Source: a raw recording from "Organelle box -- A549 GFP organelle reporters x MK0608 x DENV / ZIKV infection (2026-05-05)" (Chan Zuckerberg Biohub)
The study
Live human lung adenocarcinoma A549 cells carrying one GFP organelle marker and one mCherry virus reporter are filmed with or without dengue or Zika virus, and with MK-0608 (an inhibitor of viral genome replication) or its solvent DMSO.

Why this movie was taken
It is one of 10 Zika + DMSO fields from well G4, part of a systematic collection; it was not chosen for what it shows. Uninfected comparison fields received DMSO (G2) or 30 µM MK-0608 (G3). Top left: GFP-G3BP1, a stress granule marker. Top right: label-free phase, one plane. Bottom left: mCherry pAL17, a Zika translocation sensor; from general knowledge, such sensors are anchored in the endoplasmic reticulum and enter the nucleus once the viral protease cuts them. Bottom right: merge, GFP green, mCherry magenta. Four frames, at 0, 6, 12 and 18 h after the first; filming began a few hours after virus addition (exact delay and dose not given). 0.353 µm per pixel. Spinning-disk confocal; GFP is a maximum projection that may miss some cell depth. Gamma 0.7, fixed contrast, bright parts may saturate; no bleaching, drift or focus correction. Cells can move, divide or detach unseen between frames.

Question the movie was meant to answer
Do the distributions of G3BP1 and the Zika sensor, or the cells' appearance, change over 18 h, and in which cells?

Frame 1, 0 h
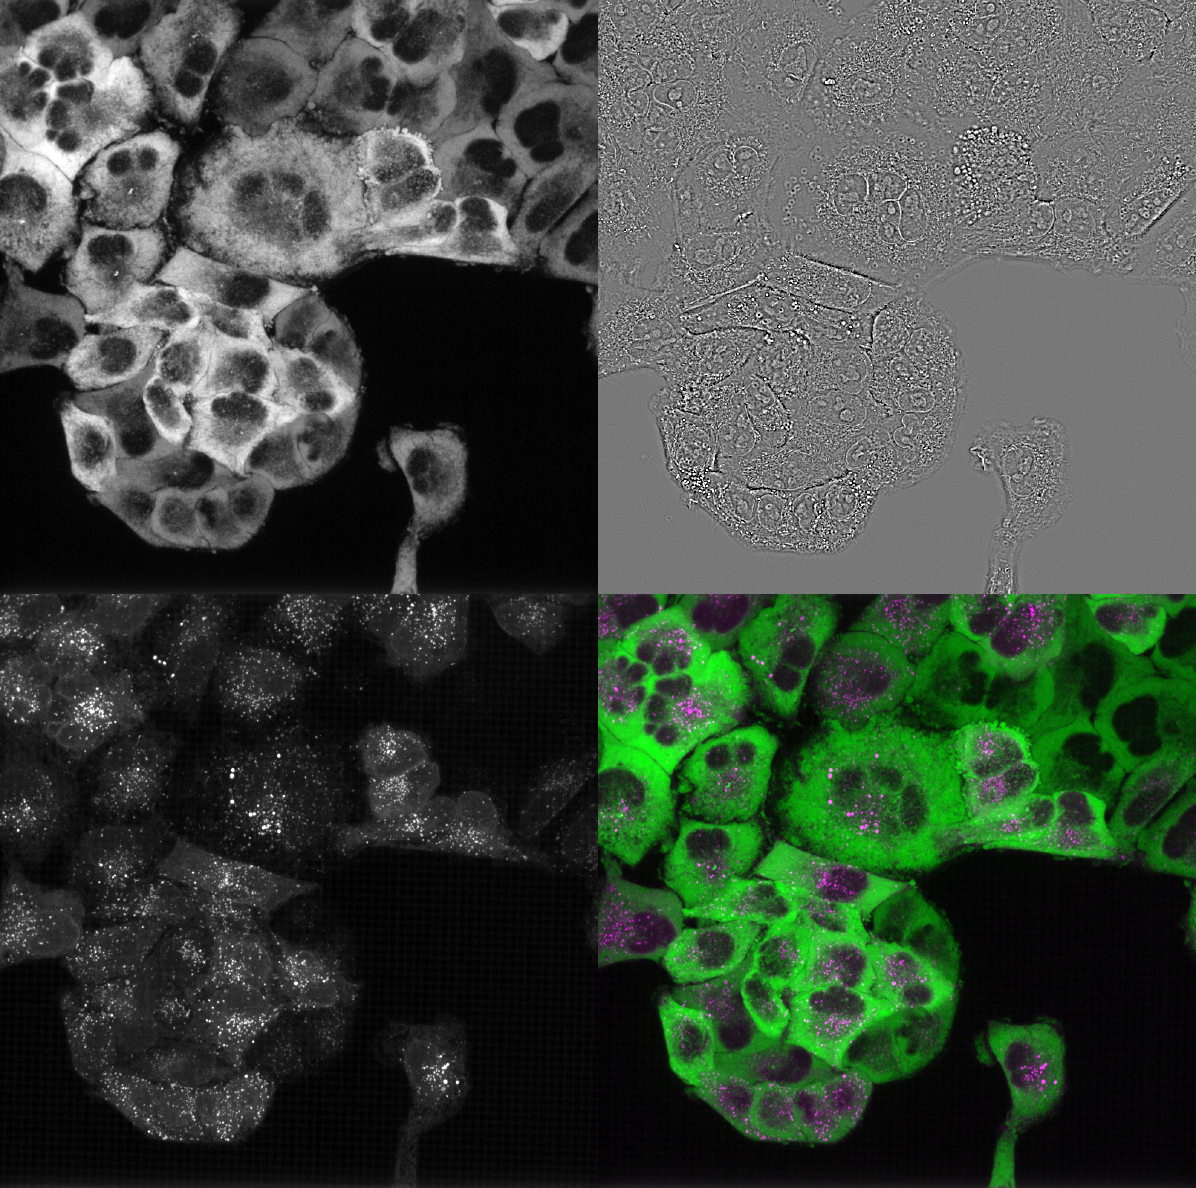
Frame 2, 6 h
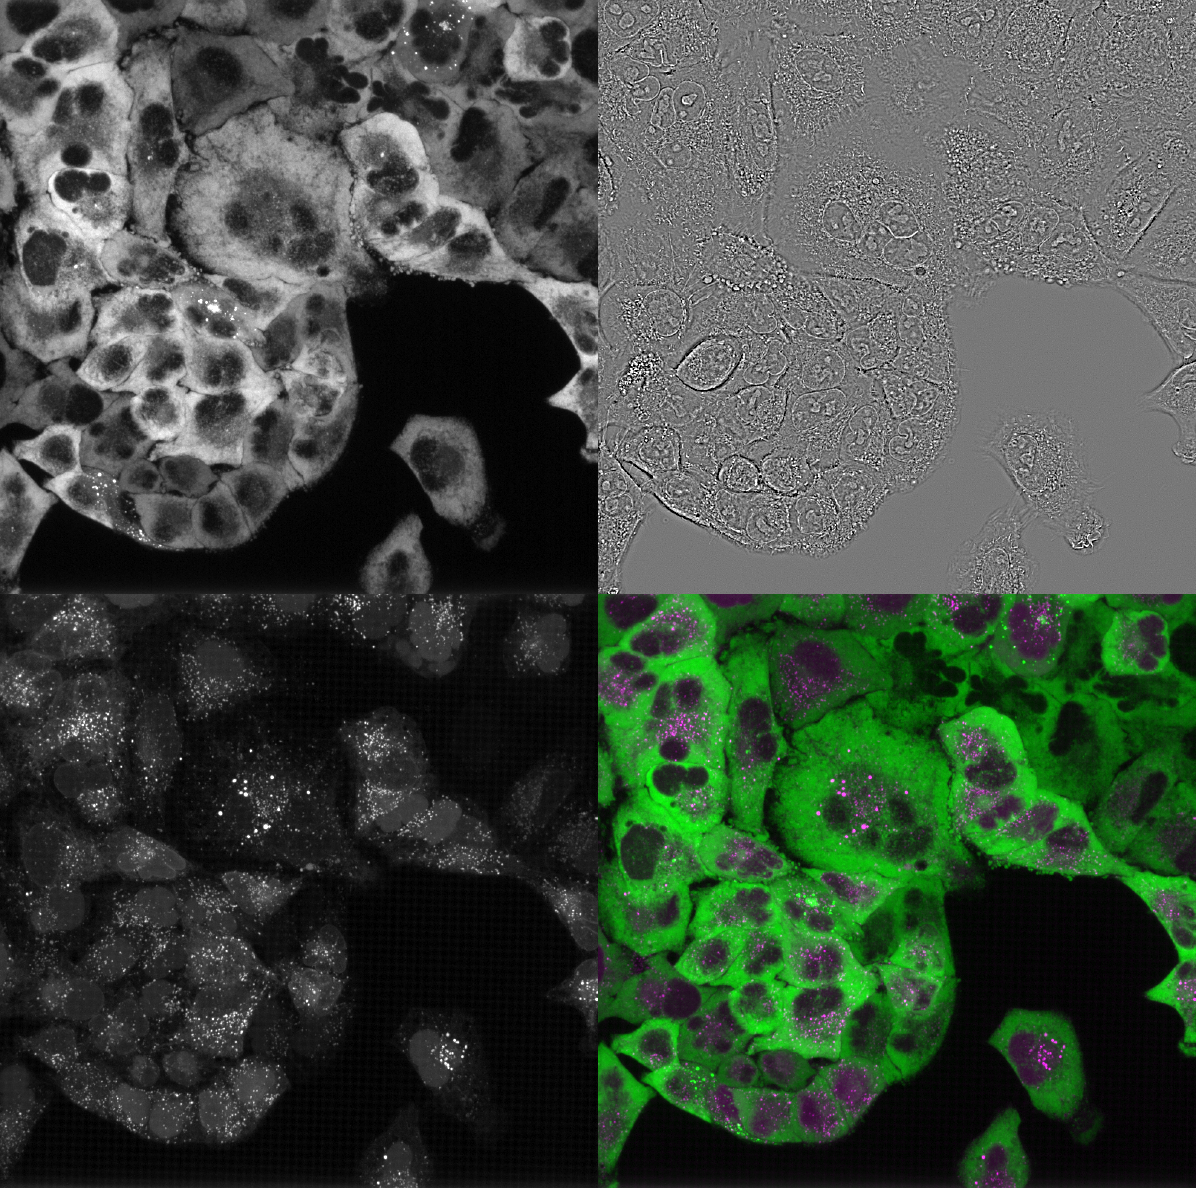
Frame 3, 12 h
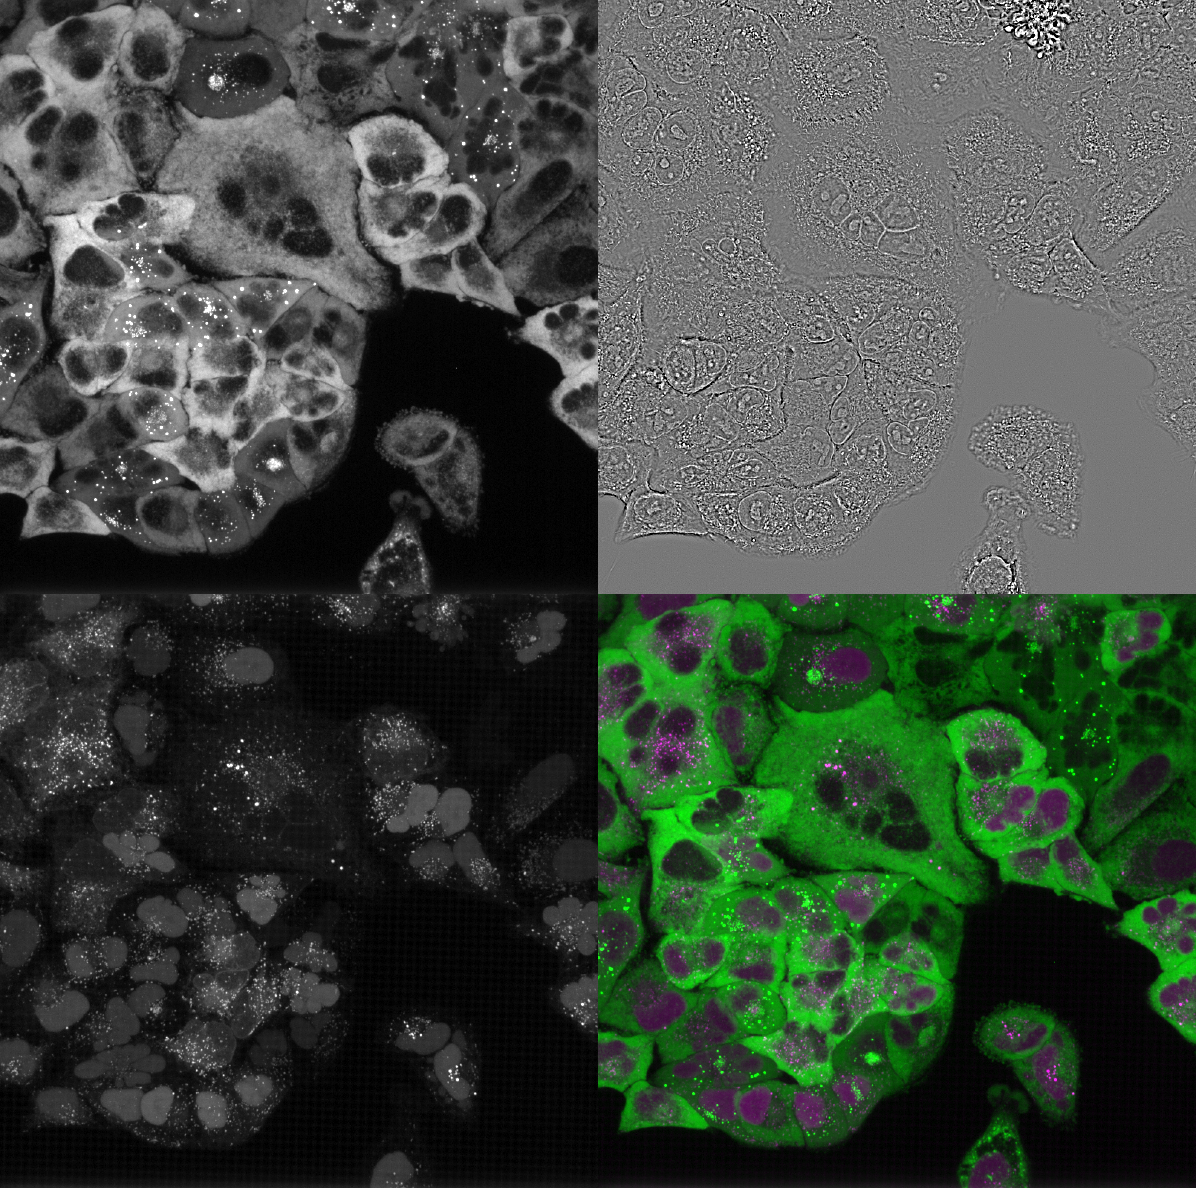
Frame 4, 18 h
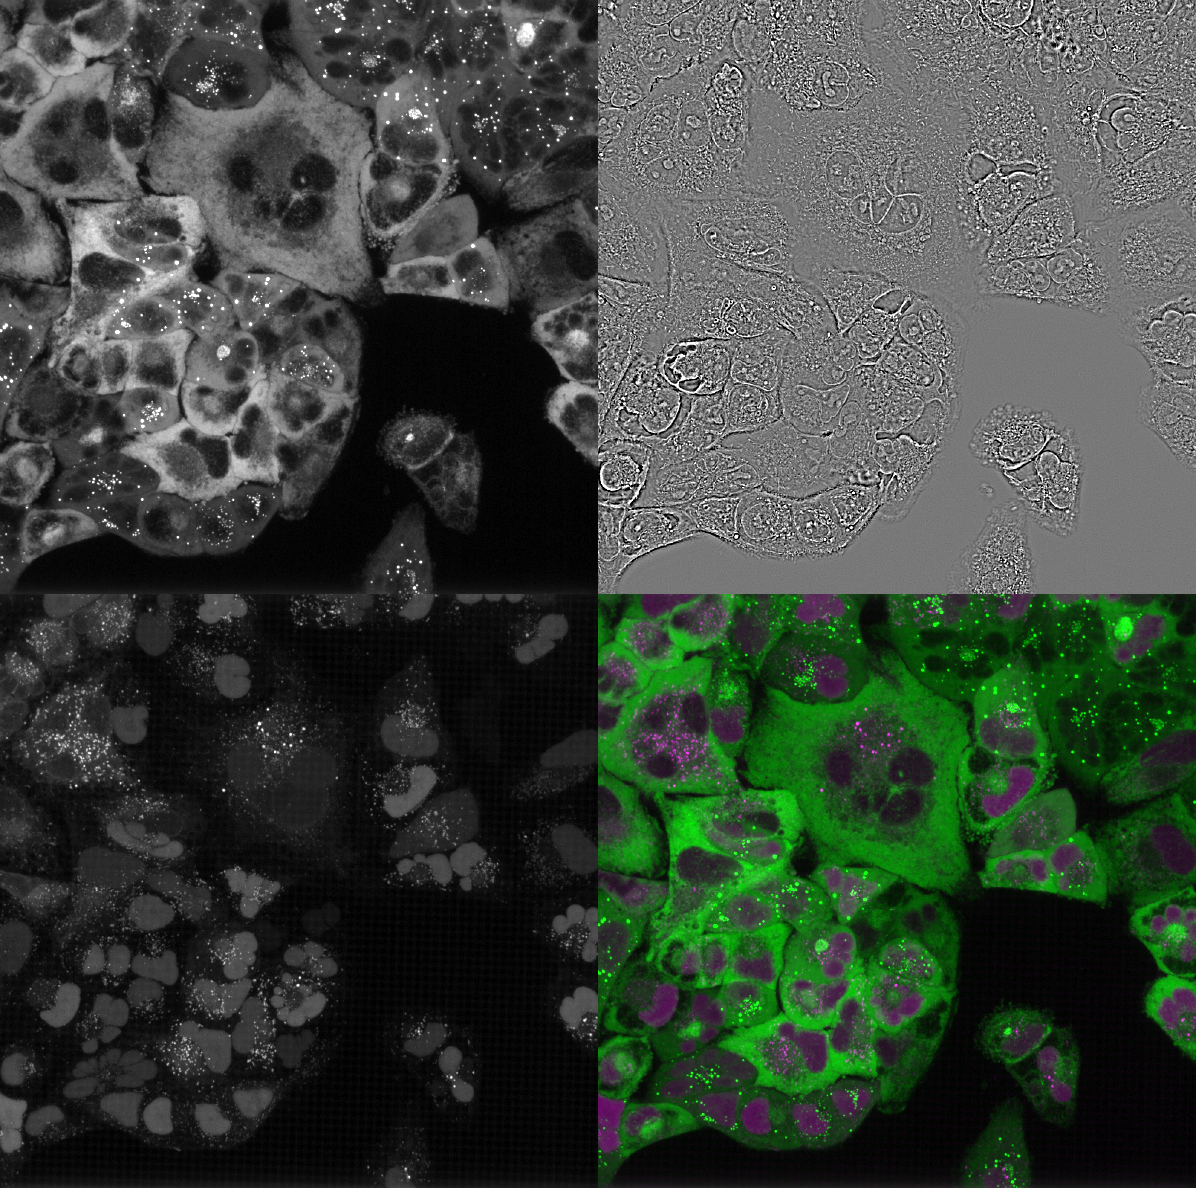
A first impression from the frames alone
A contiguous patch of the dimmest G3BP1 cells forms many well-separated granules with little readable sensor. Seen: these cells show diffuse, dim G3BP1 and little mCherry at 0 and 6 h, then carry many discrete round granules at 12 and 18 h, scattered widely rather than gathered at the nucleus. Knowledge: G3BP1 overexpression usually favours granule assembly, so strong condensation in low expressers is not what reporter level alone predicts. Inference: these could be infected cells that barely express the sensor, a clone with a lower stress threshold, or uninfected neighbours responding to interferon or released RNA. The even scatter also fits small RNase L-dependent bodies. Another dim cell group, on the right edge of the colony, has no obvious granules, so low expression alone does not explain it.

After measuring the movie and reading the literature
Granules in dim, sensor-poor cells of Zika-exposed field
A patch of dim cells with almost no infection-sensor signal forms many small G3BP1 granules, but similar granules appear in dim and bright cells in all four fields opened from one Zika-exposed well and not, by eye, in two uninfected fields, so this is probably an ordinary infection-linked response, although only one of about five patch cells gives a hint of being infected.

Three tests that would decide the matter are missing: a viral stain of the patch, RNase L and PKR perturbation, and sensor readings from equally sensor-poor uninfected nuclei. The cause below is therefore inferred.

The patch is real. A contiguous group of A549 cells right of the giant cell, with dim GFP-G3BP1 and almost no mCherry, has no granules at 0 h and many small round ones at 12 and 18 h. By eye the granules are both scattered and clustered beside the nuclear lobes; a spacing test did not decide.

The patch is not special in having granules. They appear in four of four fields opened from one Zika well, in dim and bright cells, and by eye in none of two uninfected fields that also contain dim cells. Strict spot density rises 2.5- to 3.8-fold in the Zika fields and falls in the controls, although raw interior counts rise slightly in the controls. Each condition is a single well.

Low G3BP1 level may still contribute. Granule cells are dimmer at 18 h (159 vs 205, 50 vs 40 hand-picked cells), and the few followed from 6 h lean the same way with wide overlap. Diffuse signal also falls as granules form, so dimness may partly be an outcome.

Whether each responder is infected is less clear than I first wrote. Nuclear sensor is present in 61 of 63 picked granule cells but also in 45 of 51 non-granule cells, and the median ratio is higher in granule cells in only two of four fields. The picking favoured readable sensor. Nuclear sensor is thus not sufficient, and its necessity is only suggested. In the patch, one of about five cells has a faint nucleus-shaped sensor signal by 6 h, before its granules. I favour infected cells making little sensor, at about 70%. Bystanders, at about 18%, remain possible: the other patch cells are unreadable, and refractile debris lies above the patch at 12 h.

Granule identity is untested. In every field granule cells have 1.8 to 2.8 times the nuclear-to-cytoplasmic GFP ratio of other cells, resembling the RNase L-dependent shift reported in A549. A maximum projection, overlying cytoplasm, lobed nuclei and unblinded picking could inflate that ratio. Projection could also crowd granules from different depths into false clusters, and image reduction limits their measured width. Neither would create granules only in Zika fields.

Such bodies, and their cell-to-cell variation, are known in flavivirus infection. What remains new is one live, small, unreplicated example. No paper accompanies the record.

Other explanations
Uninfected neighbours responding to interferon, released RNA or a dying cell: about 18%. For: contiguity, about 4 of 5 patch cells without readable sensor, refractile debris above the patch at 12 h. Against: faint nuclear sensor in one patch cell; few sensor-readable untranslocated cells were available, and those at or below a ratio of 1.5 were mostly granule-free (6 of 8).
Clone with a lower threshold: about 7%. For: contiguity. Against: bright cells and separate groups in four fields also respond, and dim cells at (570,155) and (570,255), with nuclear sensor, do not.
Low G3BP1 itself favouring granules, as a sole cause: about 2%. For: granule cells are somewhat dimmer, and 6 h medians lean that way. Against: dim uninfected cells have none by eye; overlap is wide.
Imaging artefact: about 3%. Uninfected fields imaged the same way lack granules; saturation is at most 0.3% of pixels.
Separately, on granule type: canonical stress granules are not excluded; PMC10830107 reports them in 10% of Zika-infected A549 cells at 24 h (genotype not stated in the passage read).

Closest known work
Nearest: PMC9651596 (opened passages): in A549, RNase L activation by poly(I:C) moves G3BP1 and other proteins to the nucleus; many dengue-infected wild-type cells form RNase L bodies and about half do not activate RNase L. Same cell line, granule look, nuclear shift and mixed response; differs in virus, fixed cells, knockouts.
PMC11234502 (opened passages): review; RNase L bodies occur in several flavivirus infections and hold subgenomic RNA of dengue, Zika and West Nile.
PMC13336449 (opened passages): RNase L is activated in a substantial fraction of Zika-infected wild-type A549; condensates of about 1 µm with G3BP1 are described.
PMC10830107 (opened passages): wild-type A549 form RNase L bodies after dsRNA; 10% of Zika-infected A549 cells had stress granules.
PMC7008361 (opened passages): defines the small spherical bodies; live GFP-G3BP1 after poly(I:C) in U-2 OS.
PMC8177694 (opened passages): RNase L activation in most, not all, dengue-infected A549.
PMC5225315 (opened passages): small eIF3B foci in about 55% of Zika-infected Huh7.
PMC6613768 (opened passages): Zika disrupts arsenite-induced granules; G3BP1 colocalises with dsRNA.
PMC9640912: search result only, dengue protease reporter in live cells.
Left as new: only the live timing in a sensor-poor, dim patch, too small a sample to be a finding.

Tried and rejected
Loose spot detector: floor of 18-27 per 10,000 px even in controls, replaced by a stricter one. Spots by GFP tercile: dominated by that floor. Nearest-neighbour clustering: undecided. Nuclear sensor ratio as a marker of granule cells: 61 of 63 against 45 of 51, not discriminating and biased by picking; my first draft quoted only the first number. Early GFP as predictor: too few cells, overlap, some unsafe points; it leans toward the first reader's low-GFP idea. 12 h cytoplasmic GFP of 73 in the patch cell: unsafe point, unused. Automatic cell segmentation and tracking: not attempted.

